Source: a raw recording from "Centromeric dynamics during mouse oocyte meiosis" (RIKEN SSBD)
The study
Confocal time-lapses of mouse oocytes in meiosis, on SUMO, PIAS ligases, Sgo2 and PP2A at centromeres, and on centromeric cohesion.

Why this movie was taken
It is one of several recordings of oocytes expressing a dominant-negative PIAS tethered to kinetochores. Here the fusion is mNeonGreen-PIAS(dn)-Rec8f-CENP-C, whose Rec8 fragment is, by its name, cleavable; a companion set uses a non-cleavable version (nc), so the two can be compared. Left panel: fluorescence, a maximum projection of 10 planes 2.6 µm apart; green is the mNeonGreen fusion, magenta is H2B-mCherry (chromosomes). Right panel: transmitted light, middle plane only. Field 30 µm, 0.119 µm per pixel; 161 frames about 5.86 min apart, 0 to 937.1 min. The meiotic stage at the first frame is not recorded, and no treatment time is given. Limits: the projection hides depth; images are smoothed, gamma 0.8, with one fixed contrast per channel, so a weak channel may show mostly background; bleaching is uncorrected; 5 frames are missing and black; jumps of the whole field are probably microscope re-centring. The recording was not chosen for what it shows and may be uneventful.
Question the movie was meant to answer (inferred from the record): in an oocyte with this cleavable tethered fusion, where is the green signal relative to the chromosomes, and how do the signal and the chromosomes' arrangement behave over time?

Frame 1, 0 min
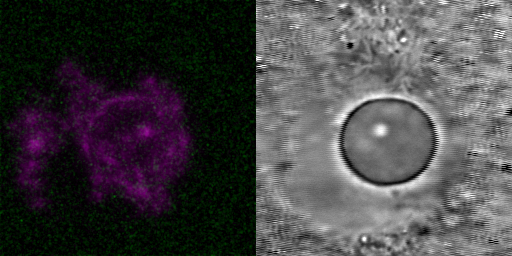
This is a mouse oocyte still in prophase I arrest, with its germinal vesicle (nucleus) intact: a smooth, granule-free nucleoplasm surrounds one round nucleolus about 11 µm across, and granular cytoplasm lies outside. H2B-mCherry shows diffuse, uncondensed chromatin, part of it forming an incomplete shell around the nucleolus and part lying apart in the nucleoplasm, probably near the envelope. No individual bivalents can be made out.

When arrest lifts, Cdk1 activity normally dismantles the envelope and nucleolus, the chromosomes condense, and a spindle aligns the bivalents. At anaphase I, separase cleaves Rec8 cohesin along the arms, while Sgo2 with PP2A keeps centromeric Rec8 dephosphorylated and so uncut, holding sister chromatids together until meiosis II.

The experiment places dominant-negative PIAS at kinetochores through CENP-C, presumably to disturb local SUMO ligation. If the Rec8 fragment between them is cleavable by separase, a cut should free mNeonGreen-PIAS(dn) from CENP-C, so loss of kinetochore signal could report cleavage; bleaching would be the rival explanation.

For now mNeonGreen barely rises above noise, with no convincing centromeric foci. The fusion may be scarce, not yet translated, or too dispersed to detect, so its localization cannot yet be judged.

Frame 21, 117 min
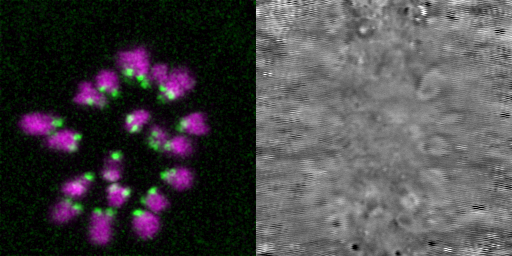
The oocyte has resumed meiosis. The nucleolus is still whole at 23 min; by 29 min only a small ring is seen and the chromatin is condensing, and by 41 min the smooth nucleoplasm's clear outline is gone and H2B forms crowded, bright masses, as expected when Cdk1 drives envelope breakdown. Over the next half hour or so the masses separate into discrete bodies, probably bivalents, spread around an open centre. From about 76 min they mostly hold this arrangement with small rearrangements.

mNeonGreen-PIAS(dn) appears together with this breakdown: absent at 23 min, faint on chromatin at 29, clear at 35, and near its full brightness by about 53-70 min. It marks compact foci, often two per mass, at the chromosome ends facing inward, while the arms point outward. That fits CENP-C targeting to mouse's near-terminal centromeres, with each pair probably the two homologues' kinetochores. In other mouse oocytes, early prometaphase bivalents form such a belt around a microtubule ball. The spindle is unlabelled here, so that is inference, but a smooth, granule-poor zone is consistent with it.

So sudden an onset suggests that centromeres became accessible to fusion already in the cytoplasm, or compacted enough to concentrate it; continuing translation may add to this. Afterwards the foci persist, so nothing suggests widespread loss of the tether, as expected before separase activation.

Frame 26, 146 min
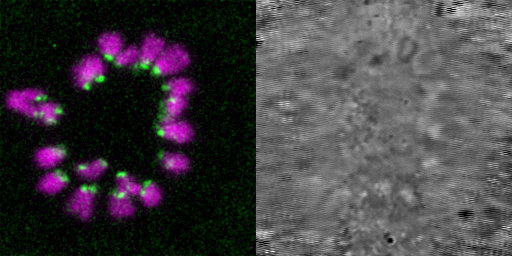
The bivalents are completing a prometaphase belt. At 117 min a few still projected over the middle. The one nearest the centre then slid about 4 µm to join its neighbours at the rim by 135 min, while another settled more slowly against the opposite side, leaving a chromosome-free core roughly 10 µm wide. Because this is a projection, the apparent outward movement may be chromosomes gliding over the top or bottom of an unlabelled microtubule ball toward its equator, with the future spindle axis pointing roughly toward the viewer. In other mouse oocytes, forces on chromosome arms help drive this before stable end-on attachment.

mNeonGreen-PIAS(dn) foci still face mostly inward, so the tethered fusion has not visibly prevented congression to the belt. At 146 min one inner bivalent lies along the rim with a focus at each end, perhaps its homologous kinetochores beginning to separate, but it may simply have rotated. Foci persist without clear dimming, giving no sign of Rec8 fragment cleavage.

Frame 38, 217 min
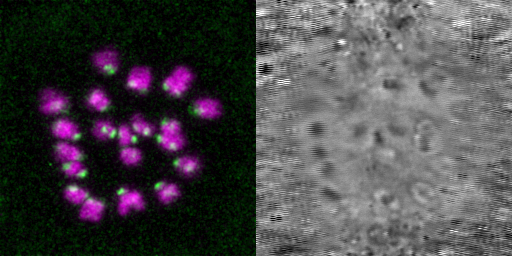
The prometaphase belt is turning into a plate, seen roughly end-on. From about 170 min, bivalents from one side of the rim move into the empty core, joined by 193 min by a separate one near the opposite rim. Movement then slows, leaving about 20 distinct bodies, close to the mouse's 20 bivalents, so homologues have probably not separated. By 217 min many rim and core chromosomes also appear as dark bodies in the single transmitted-light plane. They therefore share a similar depth, which argues against the core ones merely crossing above or below and supports a spindle axis toward the viewer. In other mouse oocytes this accompanies elongation of the microtubule ball into a bipolar spindle and biorientation.

mNeonGreen-PIAS(dn) foci now often overlie their chromosomes, and some bodies show one focus or only a faint one. Homologous kinetochores may be stacking along the viewing axis, though depth is hidden. Most foci persist, so there is still no sign of widespread Rec8 fragment cleavage; slight dimming could be orientation or bleaching.

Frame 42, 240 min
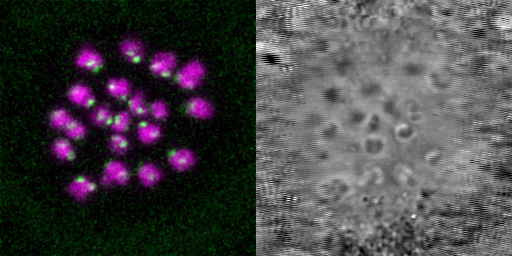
The bivalents are still converging into a shared plate. The array contracts modestly, from about 21 to 19 µm across, and the rim chromosomes on one side draw closer to the core, narrowing a gap of about 5 µm to about 3.5 µm. The touching pair at the core's edge comes apart by 234 min into two bodies. Twenty bodies remain countable, so this is two bivalents parting rather than homologues separating at anaphase.

Between 234 and 240 min the whole array turns by roughly 10° with neighbours keeping their order. A coherent turn fits chromosomes held in one spindle, though the oocyte itself may have rotated.

A core bivalent that had almost no mNeonGreen-PIAS(dn) focus at 217 min shows two by 234 min, while another loses its clear focus by 240. Such reversible changes point to tilting or depth rather than Rec8 fragment cleavage. Rim foci still mostly face inward, so biorientation along the viewing axis is probably incomplete or not resolved in this projection.

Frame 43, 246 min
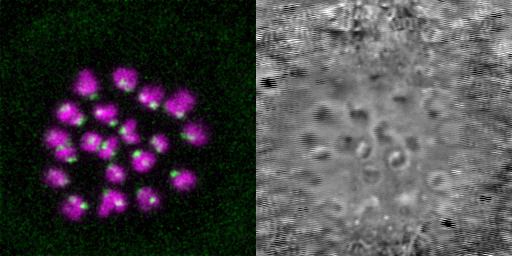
The bivalents are still jostling for places in the forming plate, with no step toward anaphase. The whole oocyte shifts by about 3 µm, its granules and chromosomes together, so that is probably re-centring. Beneath the shift, neighbours keep their order and 20 bodies remain, so homologues are still joined. The array shortens by about 1 µm along one axis but not the other, which could be further gathering or a slight spindle tilt. The core loosens: one small bivalent ends up about 1 µm farther from a core neighbour and nearer the rim, while two others come closer together. Such unequal moves probably reflect microtubule forces adjusting each bivalent separately.

The small bivalent that had lost its clear mNeonGreen-PIAS(dn) focus at 240 min shows faint signal along one side again, and a rim bivalent gains a distinct inward focus as some others fade. This exchange again favours reorientation or depth over Rec8 fragment cleavage. Inward-facing rim foci persist, so biorientation remains unproven.

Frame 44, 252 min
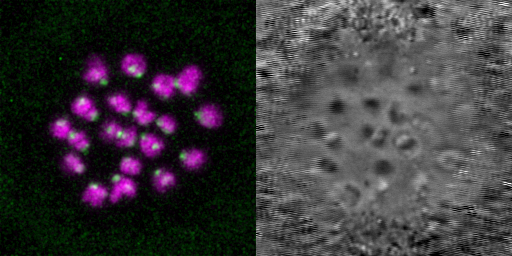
The bivalents are still adjusting within the forming plate, with no step toward anaphase. The oocyte shifts about 2 µm, cytoplasm included, probably from re-centring, and the array also turns by about 4° with neighbours keeping their order. Its overall span does not shrink, so the gathering has stalled for now.

Local moves run both ways: two neighbouring core bivalents travel together about 1 µm closer to a third, and two rim bivalents draw together by a similar amount, while a touching pair at the opposite rim parts slightly. Twenty bodies remain, so homologues are still joined. This looks like individual microtubule forces rather than collective movement, though the spindle is unlabelled.

In two bivalents the brighter mNeonGreen-PIAS(dn) focus switches between the two homologous ends. One core bivalent loses its distinct foci as it changes from a pale ring to a dark body in transmitted light, fitting a change of depth or tilt. Such exchanges argue against Rec8 fragment cleavage. A rim focus swings from facing inward to facing its neighbour, so orientations are still unsettled.

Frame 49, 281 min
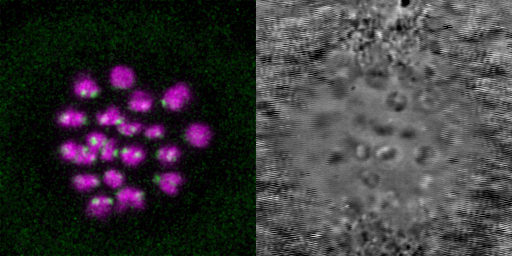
Many bivalents now share an orientation, but the array is not yet a plate seen from the side. From about 264 min, more of them, in both core and rim, are elongated in roughly the same direction, with mNeonGreen-PIAS(dn) foci toward opposite ends. Homologous kinetochores may be pulled apart along that axis, so the spindle could lie partly across the image. Against this, the elongation itself is no stronger than at 217 min, when bivalents also leaned a common way, and the array as a whole stays round. Shared orientation alone therefore does not show biorientation, and a spindle axis pointing mainly toward the viewer remains possible.

The array narrows by about 2 µm along this axis but hardly across it, from about 20 by 18 µm to 18 by 18 µm. It becomes rounder and more compact rather than flattening into a bar. On one side the core pair moves to within about 2 µm of the rim pair, from about 4; on the other, rim bivalents draw inward more unevenly. Twenty bodies remain, so homologues are still joined.

Two outlying bivalents lose clear foci while others keep bright pairs, favouring orientation or depth over widespread Rec8 fragment cleavage.

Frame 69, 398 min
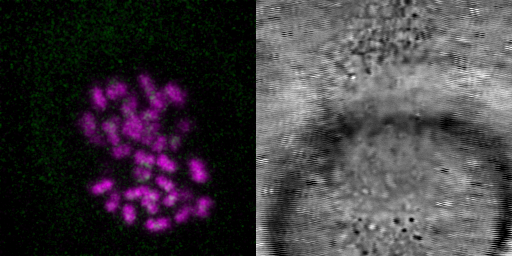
The oocyte has entered anaphase I: homologues have separated, replacing the 20 bivalents with more numerous, smaller H2B bodies in two groups roughly 9 µm apart in projection. The bivalents first gathered into a tighter, still end-on plate by 357 min, their shared orientation fading by about 322. The array then flattened by 381 min with several mNeonGreen-PIAS(dn) pairs along its short axis, so the spindle probably tilted. Bivalents are breaking into smaller bodies by 387 min and two separate groups stand about 10 µm apart along that axis by 392, so homologues parted within about 12 minutes.

A curved boundary now surrounds one group, probably a forming polar body seen obliquely, though refocusing on the cortex is possible.

mNeonGreen-PIAS(dn) foci dimmed slowly before anaphase but are still distinct at 387 min, as homologues start to part. They fade by 392 and are mostly weak, diffuse patches by 398, even where H2B stays bright. Relative to H2B the signal falls to about two thirds of its late metaphase level. Such a quick drop fits separase cutting the Rec8 fragment better than gradual bleaching. Since the foci outlast the first parting of homologues, much of the tethered fragment may be cut later than arm cohesin, perhaps because Sgo2-PP2A acts at the same place. Depth and movement also contribute, because H2B itself dims, and the residual signal suggests some fusion remains on chromosomes.

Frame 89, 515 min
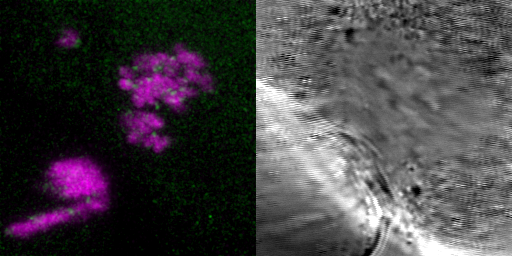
The oocyte has finished meiosis I and entered meiosis II without an interphase nucleus appearing, but its chromosomes are not yet aligned. One anaphase set clumps into a compact mass by 416 min, roughly 8 µm across at 439-457 min. From about 469-474 min it loosens, by 498 min it is a broad, straggly array, and by 515 min it forms a main cluster, a smaller group and one distant body. A smooth zone around the main cluster may be the spindle. In the lower corner, dense chromatin with a rod-like extension lies by a curved membrane, probably in the first polar body.

mNeonGreen-PIAS(dn) is weakest at about 404-410 min, roughly half its metaphase level relative to H2B. It then spreads as a patchy glow over the compact mass, regaining that level by about 445 and peaking near 463. As the mass loosens the glow falls away again, leaving discrete foci, which are uncertain and flickering at 433-457 min but clear from about 463-480 through 515. Bleaching alone cannot explain a recovery. Because the glow rises and falls with the compact state, crowding or binding to telophase chromatin probably accounts for much of it. Newly made fusion binding centromeres once separase is shut off again could account for the lasting foci.

The scatter may be prometaphase II, weakened sister cohesion or disturbed kinetochores; single chromatids cannot be told from pairs here.

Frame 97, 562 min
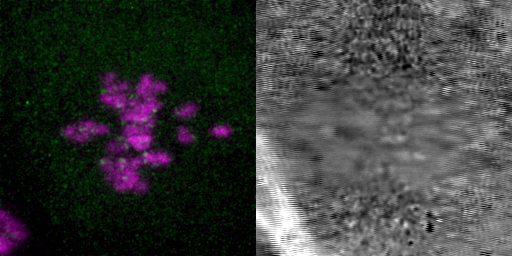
The meiosis II chromosomes are organizing on a spindle, but some do not hold alignment. The scattered array draws into a column about 14 µm long by 556 min. It lies across a granule-poor, roughly spindle-shaped zone with fine streaks at right angles to the column. This strengthens the idea that the zone is the spindle, now seen from the side, with the column a rough metaphase II plate.

By 562 min bodies lie off the plate toward both presumed poles, some 6-10 µm out; one side group has pulled about 2 µm farther from it within 6 minutes. Earlier outliers seemed to draw back by 545 min, though they may have left the view. Single chromatids that cannot biorient would behave this way, fitting weakened sister cohesion, but so would faulty attachment of intact pairs. Most chromosomes remain central, so this is not an ordinary anaphase II.

Small mNeonGreen-PIAS(dn) foci persist on plate and outlying chromosomes, so some fusion stays tethered. The probable polar-body chromatin has opened into a horseshoe by 533 min, or turned to show one.

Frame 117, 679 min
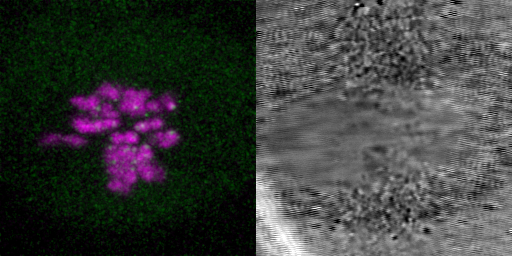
The meiosis II chromosomes keep trying to align without settling into a stable plate. From 568 to 609 min bodies lie off the plate toward one or both presumed poles in almost every frame, some 8-9 µm out. None is separate at 615-621 min, but the quiet is brief: bodies stand 6-8 µm out on both sides at 627-633, none at 638, then one reaches about 9-10 µm at 644 and others follow, on alternating sides, at 650-668. By 679 min another faint, elongated body lies about 7 µm toward one pole. Excursions thus start and end within one or two frames, about 6-12 minutes, though individual bodies cannot be followed and depth could hide some. Meanwhile the main array itself deepens along the spindle axis, from about 6-7 µm at 580 to about 9 µm at 668-679.

These excursions are not anaphase II, because no two sets part and a central mass remains. Repeated loss and renewal of microtubule attachments, perhaps through Aurora kinase error correction, is probable. Single chromatids without a sister to resist pulling would do this, but so would misattached pairs. Several bodies lie stretched along the axis at 662-679 min, perhaps from opposing pulls or neighbours overlapping end to end.

Weak mNeonGreen-PIAS(dn) foci persist, without the abrupt loss seen at anaphase I, so nothing suggests renewed widespread Rec8 fragment cleavage.

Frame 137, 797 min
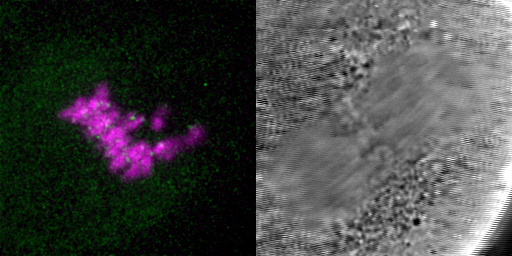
The egg is packing most of its meiosis II chromosomes into a tighter plate while a few still fail to hold alignment. The array, about 9 µm deep along the spindle axis at 679-697 min with stragglers reaching 12 µm or more, thins to about 7 µm by 715, widens again at 738 and thins to about 6 µm from 773. By 797 its core is roughly 4-5 µm thick, lying across the streaked, granule-poor spindle zone. One body stands apart on one side of the plate from 726 to 767 min, about 10 µm toward the pole at 732. It draws in to roughly 5-6 µm along the axis by 767 and is no longer separate at 773, so it probably rejoined rather than simply leaving the imaged depth. By 797 min other bodies, one in an extended chain, stretch 6-8 µm toward the same side.

With the main plate intact and no matching set moving the other way, this is not anaphase II. It fits the metaphase II arrest that Emi2 maintains in unfertilized mouse eggs, with unstable attachments or single chromatids still possible.

The spindle and plate turn together by about 40°, and the cell edge also shifts, so the egg has probably rotated. Weak mNeonGreen-PIAS(dn) foci persist on plate and outlying chromosomes, without abrupt loss.

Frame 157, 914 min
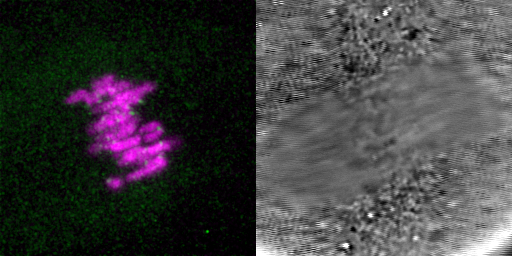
The egg still holds its meiosis II chromosomes in an active but unsettled metaphase: they leave the plate and apparently return without anaphase. Bodies lying 6-8 µm toward one pole at 797-808 min are gone by 814. On the same side a body stands 6-8 µm out from 826 to 849 min and is gone at 855; others follow at 861-867 and 890-896, gone at 873 and 902. Single bodies also stray 5-7 µm toward the opposite pole, at 832, 879 and 908 min, so both poles draw chromosomes. Their identity cannot be followed, and depth could hide some, but the rest of the plate stays together. The plate's depth wavers between about 5 and 7 µm, and by 914 min it is at the broad end, with several rod-like bodies parallel to the streaked spindle axis.

This suggests attachments repeatedly made and lost, with chromosomes drawn poleward and then back. Single chromatids remain a candidate, as do misattached pairs. Any mNeonGreen-PIAS(dn) on the outlier at 896 min is too faint to show whether a kinetochore leads it poleward.

The spindle turns about 20° as the cell edge shifts, probably egg rotation. Weak foci persist, giving no sign of another abrupt loss.

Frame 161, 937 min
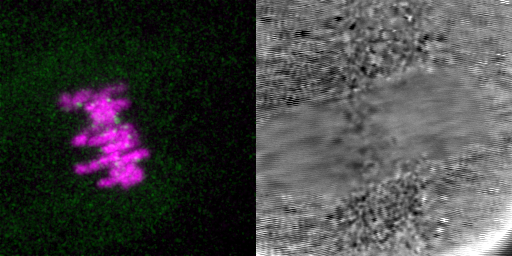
The egg ends the recording still in metaphase II, with no move toward anaphase. Its chromosomes stay within one plate across the streaked, granule-poor spindle zone, and none is seen far out toward a pole. The small separate body beside the plate at 914 min is no longer distinct by 925, so it has probably rejoined or overlapped its neighbours. Protrusion shifts sides: bodies bulging toward one pole at 914 min are less prominent by 937, while several rods extend 2-3 µm toward the other. This fits continued unequal pulling on individual chromosomes, although plate and spindle also turn by somewhat under 10°, altering the projection.

At 914 min two parallel arms share an mNeonGreen-PIAS(dn) focus at their poleward end. This could be an intact sister pair, so not every misaligned body need be a single chromatid, but adjacent chromosomes could look alike.

The foci are only slightly weaker at 925 min than at 914 or 937, no more than they vary between neighbouring frames, so depth or focus explains it better than Rec8 fragment cleavage. The only abrupt, widespread loss remains the one at anaphase I. In non-cleavable companion oocytes, anaphase chromatin largely keeps its signal relative to H2B, which supports separase as the cause without proving it.

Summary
The oocyte began in prophase I arrest, with an intact germinal vesicle and uncondensed chromatin. The nucleolus broke down soon after 23 min, and by 41 min the nuclear outline was gone and chromatin was condensing, as Cdk1 normally drives. Bivalents formed a prometaphase belt by 146 min, then filled its core and gathered. About 20 bodies from 217 to 281 min indicate that homologues were still joined. The array tightened by 357 min and flattened by 381 min. Homologues began to part by 387 min and stood in two groups by 392, the step at which separase normally cuts arm Rec8 while Sgo2-PP2A shields centromeric Rec8.

A polar body probably formed. The egg entered meiosis II without a visible interphase nucleus, its chromosomes clumped and then scattered, and they drew into a rough plate by 556 min. Until about 908 min individual chromosomes repeatedly left the plate toward either pole and apparently returned, and by 937 min there was still no anaphase II. This resembles metaphase II arrest with unstable attachments. Weakened sister cohesion is possible but unproven.

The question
The movie answers this largely. mNeonGreen-PIAS(dn) shows no foci at 0 or 23 min, then appears within about 12 minutes, as the nucleus breaks down. By 117 min it marks compact foci, often paired, at the chromosome ends, consistent with centromeres. These dim slowly but persist while bivalents move from belt to plate, and are still distinct at 387 min as homologues start to part. They fade by 392 and are weak by 398; relative to H2B the signal falls to about half by 404. It then recovers, first as a glow over the compact telophase mass, then as discrete foci from about 463-480 min that remain weak but visible to 937 min, on an unsettled meiosis II array.

Companion oocytes support cleavage. In one other cleavable oocyte (L47) the signal relative to H2B also fell to less than half at anaphase; a second (L57) lost most foci but showed no clear drop by that measure. In three non-cleavable oocytes (L9, L1, L4) the ratio stayed near or above its metaphase level, apart from one low frame at onset in L9, although foci there also looked dimmer as chromosomes moved in depth. The numbers are small and contrast differs between movies, so this is support rather than proof. Any effect of PIAS(dn) itself needs a tether without it.

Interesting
First, the fusion is lost late and comes back. Foci outlast the first parting of homologues, so the tethered fragment may be cut after arm cohesin, perhaps through local Sgo2-PP2A. Separase is normally active only briefly and is inhibited again on the way into meiosis II (PMC12436617), so newly made fusion could reload. But the telophase glow also appears, more strongly, with the non-cleavable fusion and fades as chromosomes disperse, so chromatin compaction or binding explains part of the return. Adding cycloheximide at anaphase I, or photoconverting old fusion, would separate these.

Second, meiosis II chromosomes stray up to about 10 µm toward either pole, often for only 6-12 minutes, though one drew back steadily over about 40. Single chromatids or misattached sister pairs could do this. Scattered chromosomes also occur in a cleavable (L57) and a non-cleavable (L9) companion, while another non-cleavable oocyte (L1) was seen with about 20 bodies in an orderly plate, so straying does not depend on cleavage and is not universal. Chromosome spreads with kinetochore counts, and eggs expressing a tether without PIAS(dn), would show its cause.

Third, many bivalents shared an orientation from about 264 to 299 min, in a round array, but lost it before separating roughly across that direction. Shared orientation was therefore a poor sign of biorientation. Labelling spindle poles and cortex while tracking kinetochore pairs would tell whether the spindle turned or attachments were remade.

